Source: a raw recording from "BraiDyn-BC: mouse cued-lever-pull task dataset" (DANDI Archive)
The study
25 water-restricted, head-fixed mice were trained over 15 sessions to pull a lever with the right forelimb within 1 s of a tone and hold it for water, while the dorsal cortex was imaged. The collection links cortex-wide activity to movement and learning.

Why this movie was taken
It is one recording of many, not chosen for what it shows. Female mouse VG1-GC#125 (VGluT1-Cre::Ai162, 208 days), awake, training day 9. GCaMP6s in excitatory neurons, seen through intact skull, reports population calcium, not single cells. Left panel: blue-excited fluorescence. Right panel: blue minus violet dF/F against each pixel's 25th percentile, -6.7% (black) to +36.2% (white); some blood-flow signal remains on vessels. Olfactory bulbs top, visual cortex bottom, left hemisphere left; possibly rotated or mirrored. 199 frames, 0-59.4 s, about 0.3 s apart, each averaging 9 raw frames; scale not recorded. Tones (0.2 s, each followed by a successful pull): 3.8, 17.1, 55.3 s. Water: 4.6, 17.3, 55.4 s. Lever bouts: 0.3, 4.5-6.8, 8.0-9.4, 12.6-13.2, 17.2-23.7, 26.2-27.3, 30.2-31.2, 32.7-34.2, 36.8-37.4, 38.5-39.8, 41.8-42.7, 46.2-47.2, 49.9-51.6, 55.3-59.1 s; licks mostly overlap these.

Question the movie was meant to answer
Does calcium activity across the dorsal cortex change around tones, lever pulls, licking and water, and if so where and when?

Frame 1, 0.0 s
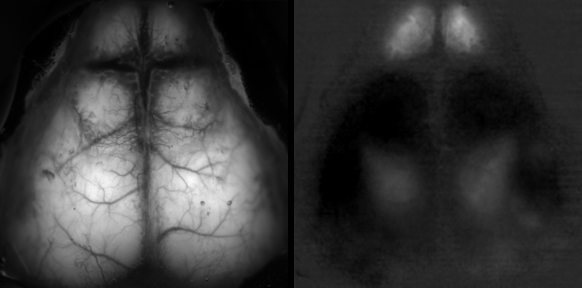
The dorsal cortex of this awake mouse is a sheet of connected areas: frontal motor cortex behind the olfactory bulbs, somatosensory cortex behind and lateral to it, then parietal, midline retrosplenial and visual cortex. When VGluT1 excitatory neurons fire, calcium enters through voltage-gated channels and glutamate receptors and binds GCaMP6s. Each pixel pools many cells and their processes, and the slow sensor smears spiking over about a second. The task asks how sound, a forelimb command, touch, licking and reward engage these areas. From other work, movement often recruits both hemispheres widely, so tone, pull and reward signals may be hard to separate.

At this moment, just before the first lever bout and well before any tone, activity is uneven but roughly symmetrical. Frontal motor and lateral, probably orofacial, sensory cortex lie below their own 25th-percentile level, suggesting quiet motor and face networks. Paired patches farther back, probably medial somatosensory to parietal cortex, are modestly raised. The olfactory bulbs are highest; their mitral and tufted cells probably carry sniffing- or odour-driven input, though residual blood-flow signal could contribute. Dark vessels in the raw fluorescence reflect haemoglobin absorption, not silent neurons. One frame cannot say whether this pattern is rest or preparation for movement.

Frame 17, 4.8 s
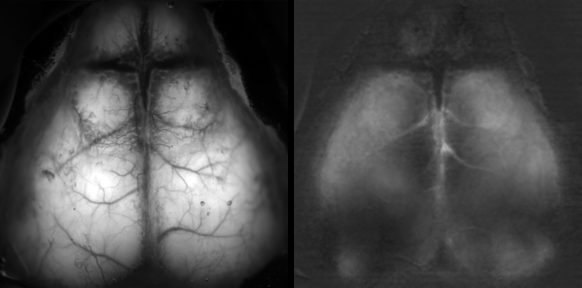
By 4.8 s, frontal motor and lateral, probably orofacial, sensory cortex are active together in both hemispheres, just after the pull began (4.5 s) and water arrived (4.6 s). The tone (3.8 s) came as cortex was going quiet: somatosensory, parietal and posterolateral areas fell further until 4.2 s, 0.4 s after tone onset, and only at 4.5 s did frontal cortex rise. So no broad tone response appears before the pull, though a small one could be hidden in that fall. The rise probably combines forelimb command, touch and licking; its near symmetry, despite a right-limb pull, argues against a purely contralateral motor signal.

The same frontal-lateral network had risen more weakly at 1.2-1.5 s, after the uncued lever bout, so it does not need a tone. Posterior cortex also acts independently: left visual cortex flared at 3.3 s, before tone or pull, and had subsided by 3.9 s, perhaps spontaneous or visually driven activity. The olfactory bulbs lost their early elevation by 2.4 s, perhaps because sniffing changed. The vessel-shaped midline signal is residual blood flow, already present before the tone.

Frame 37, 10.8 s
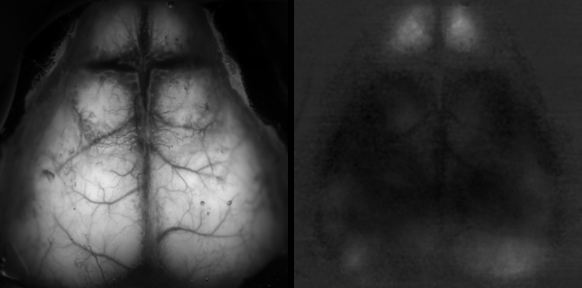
The rewarded pull spread quickly from frontal and lateral cortex to limb cortex and visual areas, then activity fell across most of the cortex. Frontal-lateral cortex peaked at 5.1 s; the paired patches, probably medial (limb and trunk) somatosensory to parietal cortex, were already rising at 4.8 s, peaked from 5.4 s and peaked again at 6.6-6.9 s, when visual cortex was active too and frontal motor cortex had dimmed. The lag at onset is only about 0.3 s; the clearer difference is that the patches last as long as the bout. This fits command followed by limb and postural feedback, but an arousal-linked wave could look similar.

The uncued bout at 8.0-9.4 s brought only a weak frontal-lateral rise, peaking at 8.4 s. The paired patches stayed up at 9.9 s, then faded by 10.8 s, when most cortex was below its 25th-percentile level: a quiet state after movement, perhaps with some blood-flow undershoot. Right visual cortex persists. The olfactory bulbs, raised by 6.3 s, dipped to about half at the start of that bout (8.1-8.4 s) and recovered by 9.0 s, perhaps because sniffing changes when the mouse pulls and licks. The vessel signal, fading by 6.9 s, returned briefly at 8.4 s.

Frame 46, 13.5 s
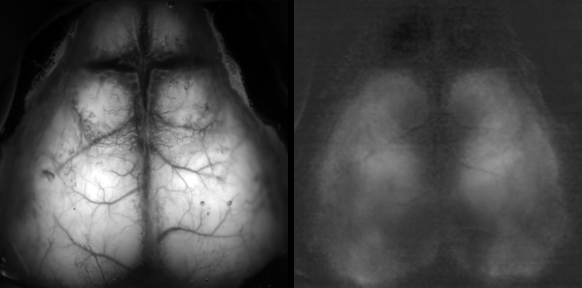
After the quiet state, excitatory cells in two midline areas became active together before the mouse moved the lever. From 11.4 to 12.0 s, medial frontal, probably secondary motor, cortex and retrosplenial cortex stood above the paired somatosensory patches, and visual cortex fell low. These midline areas are known to be connected. The body was at its stillest of the clip from 10 to 12 s by the load sensor, so a resting network is likelier than movement, although preparation without movement cannot be excluded.

The uncued bout (12.6-13.2 s) then reversed this balance. Cortex dipped at 12.3 s, when the paired patches were darkest; frontal cortex and patches of visual cortex began to rise at 12.6 s, frontal-lateral cortex was broadly active by 13.2 s, and the paired patches were among the most active areas by 13.5 s. This repeats the rewarded pull's front-to-back order without tone or water, so movement, its feedback or arousal probably drives it. The strong response to so short a bout shows that size does not simply follow lever time.

The olfactory bulbs fell below baseline as cortex rose. The vessel signal lasted under a second, perhaps partly brain motion rather than slow blood flow alone.

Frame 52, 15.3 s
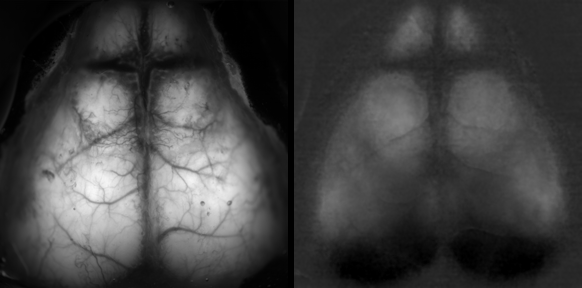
Cortex wound down after the uncued bout, then frontal and lateral areas reactivated abruptly with no tone or lever movement. Frontal cortex dimmed first, by 14.1 s, while the paired somatosensory patches peaked around 13.8 s, lingered to 14.4 s and were nearly gone by 15.0 s. Their slower fade probably combines ongoing limb or postural feedback with GCaMP6s decay.

Between 15.0 and 15.3 s, frontal motor cortex and posterolateral areas, perhaps whisker or auditory cortex, rose together in both hemispheres. So fast and widespread a rise suggests synchronous firing rather than blood flow alone. Unrecorded whisking or face movement, or a spontaneous network event, could drive it; the next tone is 1.8 s away. Visual cortex, falling since 14.4 s, became deeply low, probably from reduced firing, though residual blood-flow signal may contribute. This resembles the frontal-high, visual-low state at 12.0 s, without the clear retrosplenial peak.

The olfactory bulbs rose by 13.8 s and stayed high through both cortical states, so they do not simply oppose cortex.

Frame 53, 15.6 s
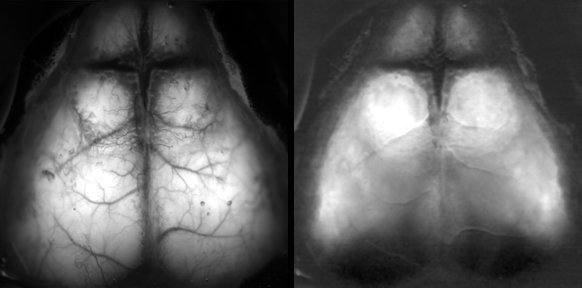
The reactivation that began at 15.3 s has become a strong bilateral burst in the frontal-lateral network, still without tone, water or lever movement. Within 0.3 s, frontal motor cortex rose from about 10% to about 30% on both sides, reaching the top of the dF/F scale on the left, and lateral sensory cortex rose back to the posterolateral areas. The raw fluorescence climbed as much as the corrected signal and the vessels hardly moved, so neither blood nor brain motion can account for the burst; slight motion explains only the sharpened vessel edges. Many excitatory cells probably fired together. A face, whisker or body movement, arousal or a spontaneous event could drive it. So could an interictal-like discharge: in some GCaMP6 mouse lines, large, brief, bilaterally symmetric events are strongest in anterolateral cortex and weak or absent in visual cortex (PMC5604087). Only a field-potential recording could show that here.

The paired somatosensory-to-parietal patches rose less, perhaps because limb feedback is weak or delayed. Visual cortex remains lowest but is less depressed, partly perhaps from light scattered by neighbouring areas. The slightly stronger left frontal response could be contralateral to right-limb effort, but no pull supports that. The olfactory bulbs rose slightly.

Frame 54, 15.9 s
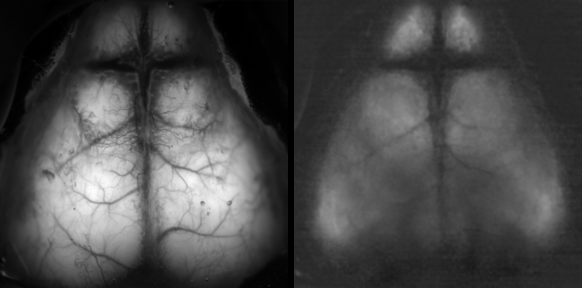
The frontal-lateral burst collapsed within 0.3 s, leaving a modest bilateral activation. Frontal motor cortex fell from about 30% to 11%, and the raw fluorescence fell with it while brain position and the blood-sensitive reference changed little, so the peak was probably a real, very brief calcium event. The fall is quick for GCaMP6s. One possibility is a single synchronous volley, after which excitatory cells fell silent and a small calcium load cleared fast; prolonged movement-related firing should fade more slowly. An interictal-like discharge therefore remains as plausible as a brief movement.

Visual cortex returned to baseline, recovering on its own course while the front collapsed. Posterolateral areas, perhaps auditory or whisker cortex, remain among the most active parts of cortex on both sides, and small paired medial frontal patches stay raised. This residue could be decaying calcium, lingering sensory input or continued firing, still over a second before the tone. The olfactory bulbs kept rising and are now the brightest region, perhaps through renewed sniffing.

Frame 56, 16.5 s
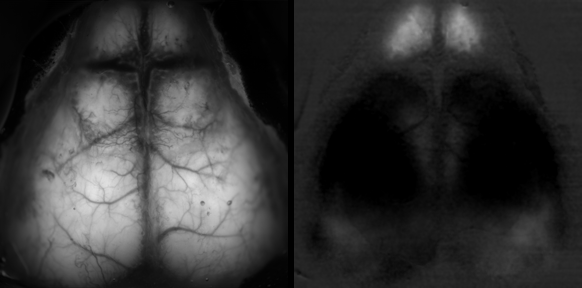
Excitatory activity across frontal and somatosensory cortex has dropped into a deep, bilateral quiet state, with no lever movement and 0.6 s before the tone. Lateral frontal-sensory cortex and the paired somatosensory-to-parietal patches were already below baseline at 16.2 s; by 16.5 s a broad somatosensory territory in each hemisphere had reached the bottom of the dF/F scale. Dimmer raw fluorescence there supports a real loss of signal. Firing probably stopped together, perhaps through reduced thalamic drive or arousal as the mouse became still, while GCaMP6s released calcium. Haemoglobin absorption left after the burst may deepen the fall.

The quieting is selective. Medial frontal patches and a strip toward retrosplenial cortex stood out at 16.2 s and then faded more slowly, recalling the midline pattern at 11.4-12.0 s. Visual cortex, however, stays near baseline this time, so the two states differ. Posterolateral areas weaken but remain raised. The olfactory bulbs stay high, showing that this is not a brain-wide drop. Any tone response will now start from an unusually low baseline.

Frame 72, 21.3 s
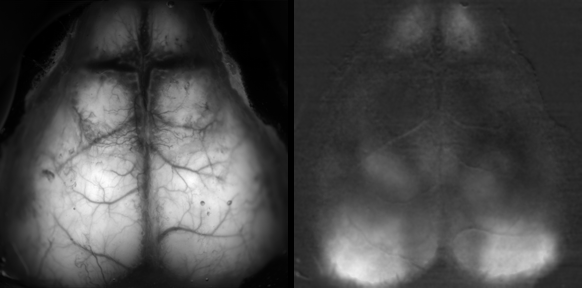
Cortical activity moved from a weak frontal response and a strong right forelimb-area response to sustained somatosensory activity, then to a strong bilateral flare in visual cortex. Tone, pull and water fell within 0.2 s (17.1-17.3 s), so GCaMP6s cannot separate them. By 17.4 s the deep quiet had lifted to near baseline, and by 17.7 s frontal-lateral cortex was only modestly raised (about 4-7%).

The paired somatosensory-to-parietal patches rose with frontal cortex rather than after it, reaching 9-12% by 18.0 s, and right lateral forelimb-area cortex reached about 17%, more than twice its left counterpart. As frontal cortex dimmed, the patches stayed strong from 18.9 s through 20.4 s, fitting limb or postural feedback during the hold. They were weaker by 21.3 s although the lever bout continued, perhaps as feedback adapted or posture changed. The stronger early response on the right, the side of the pulling limb, opposes a simple contralateral signal; bracing by the left limb could explain it.

Visual excitatory cells then activated together between 20.4 and 21.3 s, most strongly laterally, without a new tone or water. Raw fluorescence also brightened there. Visual input, eye movement or a spontaneous event could drive this; it resembles the 3.3 s flare but involves both hemispheres. The olfactory bulbs dropped to baseline at 17.7-18.0 s, just after the pull and licking began, then recovered by 18.9 s.

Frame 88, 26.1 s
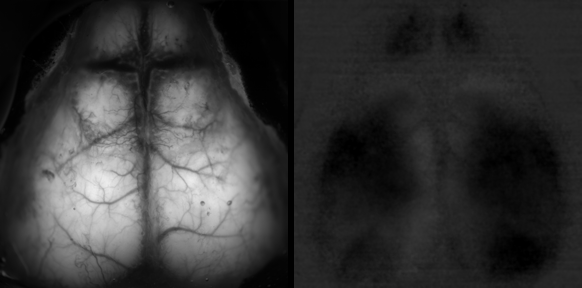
Excitatory activity left visual cortex, returned to the paired somatosensory-to-parietal patches, then engaged a broad network led by medial frontal and retrosplenial cortex before another deep quiet. The visual flare had mostly gone by 22.2 s, with only a left posterolateral remnant, so it was a brief event within the long lever bout. The paired patches weakened at 22.8 s but were strong again at 23.7 s and peaked at 24.0 s, just after the bout ended. This waxing makes simple feedback adaptation, suggested earlier, less likely; changing posture or limb load fits better.

Compact lateral areas strengthened at 24.6 s, and by 25.2 s medial frontal (about 16%), posterolateral and retrosplenial cortex were active bilaterally, with frontal motor and lateral cortex less so; midline cortex then outlasted frontal motor cortex to 25.5 s. There was no lever movement, tone or water, and the load sensor shows the body nearly still, so spontaneous synchrony or an internal state is likelier than whole-body movement, though face movement is unrecorded. By 26.1 s, 0.1 s before an uncued bout, somatosensory and right visual cortex were very low while midline areas stayed nearer baseline. This repeats the burst-then-quiet sequence of 15.3-16.5 s, but the olfactory bulbs now fell too, perhaps with altered sniffing.

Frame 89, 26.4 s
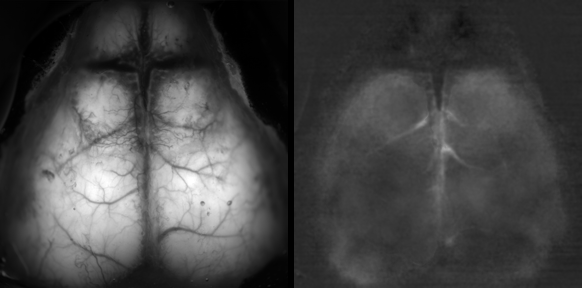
The cortex came out of its deep quiet within 0.3 s, as an uncued lever bout began at 26.2 s. Frontal motor and lateral, probably orofacial, cortex rose on both sides to a modest level, most clearly along the anterior and lateral frontal edge, and left posterolateral visual cortex rose too. The paired somatosensory-to-parietal patches recovered to near baseline, with only a faint rise on the right, which fits the earlier frontal-first order. With no tone or water, motor command or movement-linked arousal probably drives the firing. Because GCaMP6s rises slowly, some of that firing may have preceded lever motion.

The midline sinus and its tributary veins also brightened abruptly. This signal has appeared near other bouts, and is probably brain motion or a fast shift of venous blood as the body tenses. It may inflate the cortical rise. The olfactory bulbs stay low, again apart from cortex.

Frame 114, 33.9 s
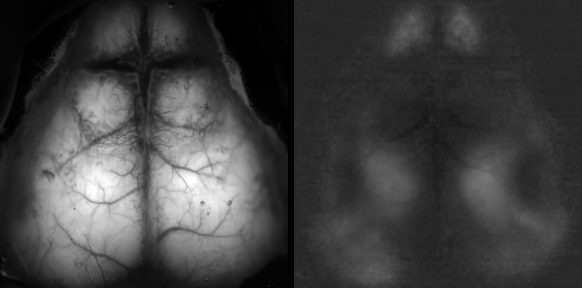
Three uncued lever bouts each engaged frontal-lateral cortex and then the paired somatosensory-to-parietal patches, with no tone or water. In the first (26.2-27.3 s), frontal motor and lateral cortex peaked at 26.7 s (about 10-15%); the patches grew as the front dimmed, were strong at 27.6 s and peaked at 27.9-28.2 s (about 15% on the left, 20% on the right), then only faint patches remained by 28.8 s. This lag of about a second fits limb or postural feedback, with slow GCaMP6s decay.

Medial frontal and retrosplenial cortex rose together at 29.4 s, and at 30.0 s, 0.2 s before the second bout, lateral somatosensory and visual cortex were deeply quiet while midline areas stayed near baseline. The patches peaked at 30.9-31.2 s and halved by 31.5 s. As the third bout began at 32.7 s, medial frontal, retrosplenial and posterolateral cortex were mildly raised and visual cortex low; by 33.9 s this had reversed to strong patches and raised left visual cortex. Relative midline activity before or at bout onset could reflect preparation, but it also appears between movements, so spontaneous state cycling is as likely.

The olfactory bulbs were low or falling around each onset, lowest about 0.5 s into each bout (26.7, 30.6, 33.0-33.3 s), then rose within a second or so. Nasal sampling may pause during pulling and licking and resume afterwards.

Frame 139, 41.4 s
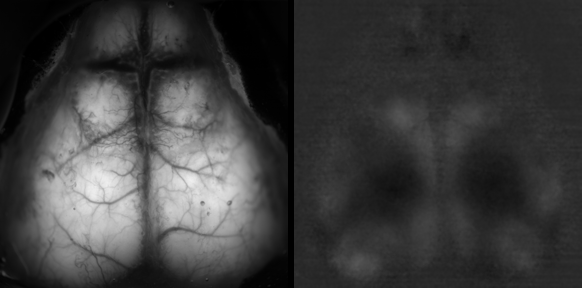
Excitatory cells cycled from quiet to widespread activity across two uncued lever bouts, then settled into the selective midline state. At 35.1 s, after the previous bout, the paired somatosensory patches and retrosplenial cortex were both below baseline, while small lateral and visual areas stayed raised. At 36.3 s, 0.5 s before the next bout, lateral, frontal and left visual cortex were rising, medial frontal cortex with them, but retrosplenial cortex stayed at baseline. The joint midline state therefore does not precede every bout, so the case for preparation is weak.

The first bout engaged almost the whole dorsal cortex: frontal motor and lateral cortex peaked at 37.2 s (about 13-16%), the paired patches at 37.2-37.5 s, and visual cortex on the left most; all were fading by 37.8 s. The second bout brought a smaller frontal rise by 39.0 s with the vein signal, probably partly motion, and patches peaking at 39.3 s. As these fell, lateral and medial frontal spots stood out at 39.9 s, stronger on the left. At 41.4 s, 0.4 s before another bout, medial frontal and retrosplenial cortex stood above quiet somatosensory patches while the load sensor was low, perhaps a recurring network state of a still mouse.

The olfactory bulbs were high at 36.3 s but dropped steeply as the first bout began (36.9-37.2 s); they were already low as the second bout began and rose during it, by 39.6 s. The fall can thus come at onset rather than before it.

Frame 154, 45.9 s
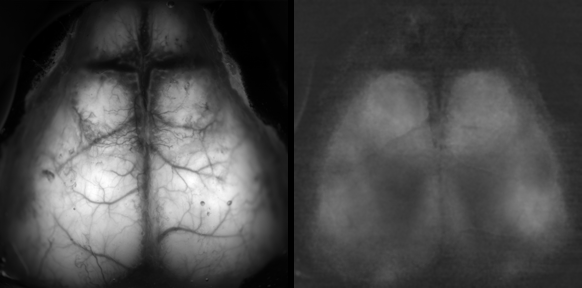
Excitatory activity ran through another movement-and-quiet cycle, then frontal motor and lateral sensory cortex became strongly active in both hemispheres about 0.3 s before the next uncued bout. At 42.0 s, just after the previous bout began, frontal-lateral cortex rose modestly alongside the transient vein signal, probably partly brain motion. By 42.9 s the paired somatosensory patches had followed, more on the left; since the right led at 18.9 s, neither side consistently dominates.

Most cortex was quiet by 43.8 s. At 44.4 s retrosplenial, medial frontal and right visual cortex rose while the patches stayed low, 1.8 s before lever movement. The midline state had faded by 45.0 s, so it looks more like a recurring network state than immediate preparation.

The 45.9 s rise includes right posterolateral cortex but spares the patches and lacks bright veins, favouring neural activity. It could be motor command, or whisker, face or postural movement preceding the pull. The olfactory bulbs peaked at 42.9 s and were lowest at 44.4 s, perhaps as sniffing changed.

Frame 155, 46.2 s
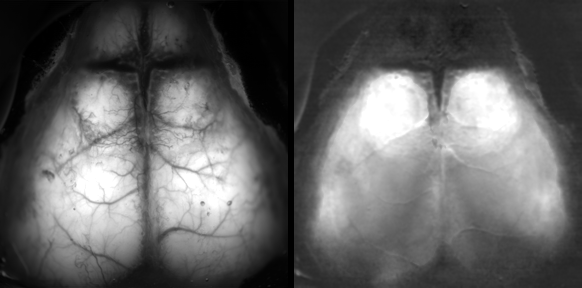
The frontal-lateral activation that began before lever movement has surged as the uncued bout starts at 46.2 s, with no tone or water. Within 0.3 s, frontal motor cortex on both sides went from about 12% to 35%, the top of the dF/F scale, and lateral sensory cortex strengthened back to the posterolateral areas. The surge grows from the smooth pattern seen at 45.9 s and raw fluorescence brightened just as much, with too little brain movement to produce it, so most of it is probably calcium entering many excitatory cells at once. Motion explains only the sharp vessel edges.

Its map and size closely match the burst at 15.6 s, when no lever moved. So this may be the same kind of synchronous event falling at a bout onset, rather than a motor command scaled to the pull; motor command, face or postural movement, or arousal may add to it or trigger it.

The paired somatosensory patches rose too (about 18%) but remain weaker than frontal and lateral cortex. Posterior visual cortex rose little and the olfactory bulbs stayed low, so the surge is regional. Its near symmetry again argues against a purely contralateral forelimb signal.

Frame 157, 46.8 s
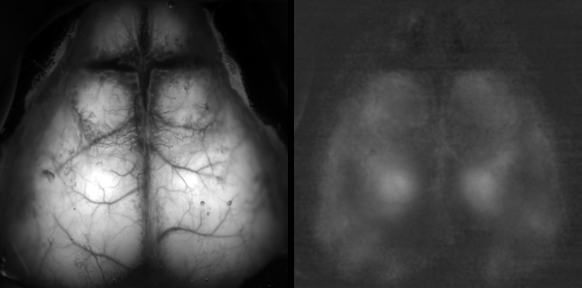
Activity has shifted from frontal-lateral cortex to the paired somatosensory-to-parietal patches while the uncued lever bout is still under way. Frontal motor cortex fell from about 35% to 21% by 46.5 s and to only slightly raised (about 6%) by 46.8 s. Raw fluorescence fell in parallel, so the surge was probably a real but very brief synchronous discharge that ended abruptly, although the fall is quick for GCaMP6s. The sinus and vein signal peaked with the surge at 46.2 s, was still prominent at 46.5 s as cortex dimmed around it, and had almost gone by 46.8 s.

The patches nearly held their signal (18 to 16%) as their surroundings dropped, becoming compact and bilateral, with a faint anterolateral extension on the right, perhaps toward forelimb cortex. Raw fluorescence also stays bright at the left patch. They reflect continued firing rather than the tail of the surge, fitting limb or postural feedback. Their near symmetry argues for bilateral posture or bracing as well as right-limb touch. The olfactory bulbs stay low.

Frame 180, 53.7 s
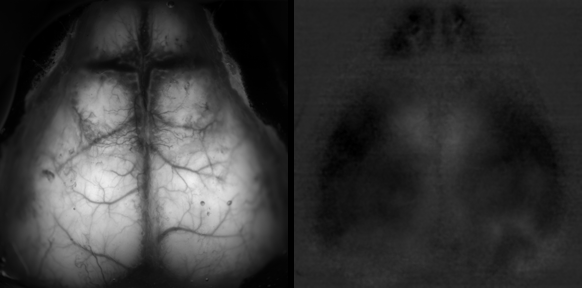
Excitatory activity passed through another quiet-movement-quiet cycle and ended in the selective midline state, 1.6 s before the tone. After the last bout, most cortex was quiet at 48.0 s, apart from small medial frontal and paired lateral spots, perhaps auditory or secondary somatosensory cortex.

Visual cortex flared first, on both sides at 48.9 s (about 20%), while frontal-lateral cortex was still below baseline. By 49.2 s visual cortex was already falling and frontal motor and lateral, probably orofacial, cortex flared bilaterally (about 20-30%), while the paired somatosensory patches stayed low. This was 0.7 s before the uncued bout and before any lick contact, and the body was nearly still, so preparation to lick or pull, a face or eye movement, or a spontaneous event is likelier than movement of the whole body. Raw fluorescence brightened as much and the vein signal was absent, so the flare is probably neural. It was narrower than the 46.2 s surge, sparing medial and posterolateral cortex.

During the bout, activity moved through frontal cortex into lateral somatosensory cortex by 50.4 s, just after the veins lit up, and the patches peaked at about 51.0 s; patches and visual cortex outlasted lever movement at 52.5 s. This again fits delayed limb or postural feedback plus slow GCaMP6s decay.

At 53.7 s, lateral cortex is deeply low while medial frontal and retrosplenial cortex stand out. The olfactory bulbs, high at 51.3-52.5 s, have fallen too, perhaps as sniffing changed.

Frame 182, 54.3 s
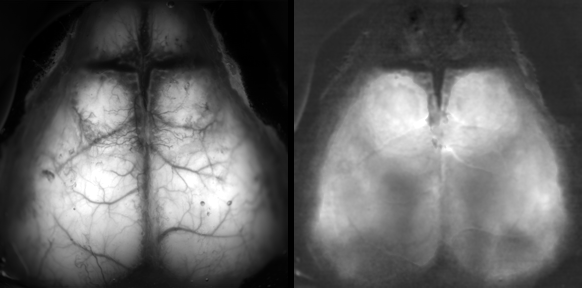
The selective midline state has given way to a strong bilateral activation of frontal motor and lateral sensory cortex, with no lever movement or water and 1.0 s before the tone. By 54.0 s excitatory cells around the already raised medial frontal patches were active across frontal cortex, while lateral cortex rose less. By 54.3 s frontal cortex was at about 25% and its medial part above 30%, near the top of the dF/F scale, and lateral, retrosplenial and posterolateral areas, perhaps whisker or auditory cortex, were strong too.

Raw fluorescence brightened equally over cortex and the brain moved too little to matter there, so this is probably real calcium entry; only the sharp vein edges need motion or blood. The map closely resembles the bursts at 15.6 and 46.2 s, pointing to a recurring synchronous event. Whisking, face or postural movement, arousal or an interictal-like discharge could drive it; the tone cannot.

The paired somatosensory-to-parietal patches and part of right visual cortex lag, consistent with little limb feedback yet. The olfactory bulbs recover only partly.

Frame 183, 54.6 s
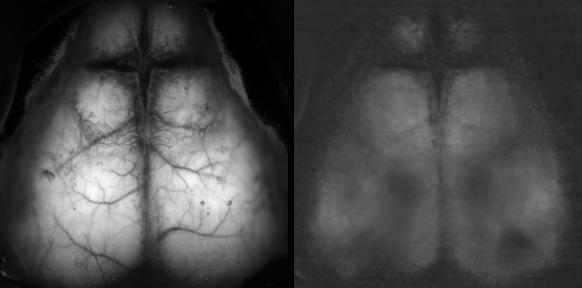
The frontal-lateral activation collapsed within 0.3 s, leaving a modest bilateral response 0.7 s before the tone, with no lever movement or water. Frontal motor cortex fell from about 25% to about 7%, and its medial part from over 30% to about 12%. As at 15.9 s, raw fluorescence fell together with the corrected signal, so the burst was probably a real, very brief synchronous discharge; the fall is quick for GCaMP6s, suggesting that firing stopped abruptly across a large population.

What remains is smooth and regional. Medial frontal, frontal motor and posterolateral areas, perhaps whisker or auditory cortex, stay raised on both sides, while the paired somatosensory-to-parietal patches and part of right visual cortex lie nearer baseline. This fits a brief unrecorded face movement with little limb feedback, or a spontaneous or interictal-like event with none. The olfactory bulbs rose above baseline, perhaps through sniffing.

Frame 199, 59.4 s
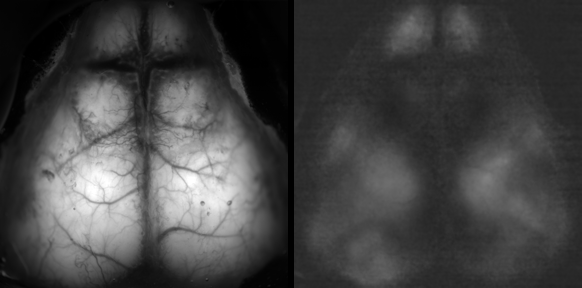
The rewarded pull engaged the paired somatosensory-to-parietal patches more strongly and far longer than frontal motor cortex. The burst had given way to a bilateral quiet by 54.9-55.2 s, when frontal and especially lateral cortex lay below baseline, so tone and pull (55.3 s) met a quiet cortex, as they did at 17.1 s. By 55.5 s the patches were already raised (about 9%), and frontal motor cortex rose too but only to about 8% at 55.8 s before fading. By 56.1 s the patches were stronger and lateral, probably orofacial, cortex was mildly raised on both sides, fitting licking. Posterolateral cortex stayed low, so no clear auditory response appears, though blood-flow signal could mask one.

The patches were strong to 57.9 s, spreading anterolaterally, more on the right, perhaps into forelimb cortex, then dimmed by 58.5 s. At 59.4 s, after release, they had recovered partly and extended laterally, probably with limb or postural adjustment. Left visual cortex rose from 57.3 s, and the olfactory bulbs, slightly lower at 55.8-56.1 s, were high from 57.0 s, perhaps through sniffing after the first licks.

The vein signal, variable but present from 55.2 to 58.5 s and gone by 59.4 s, shows that the earlier sub-second description was not general; sustained brain displacement or venous blood change during the hold is likely.

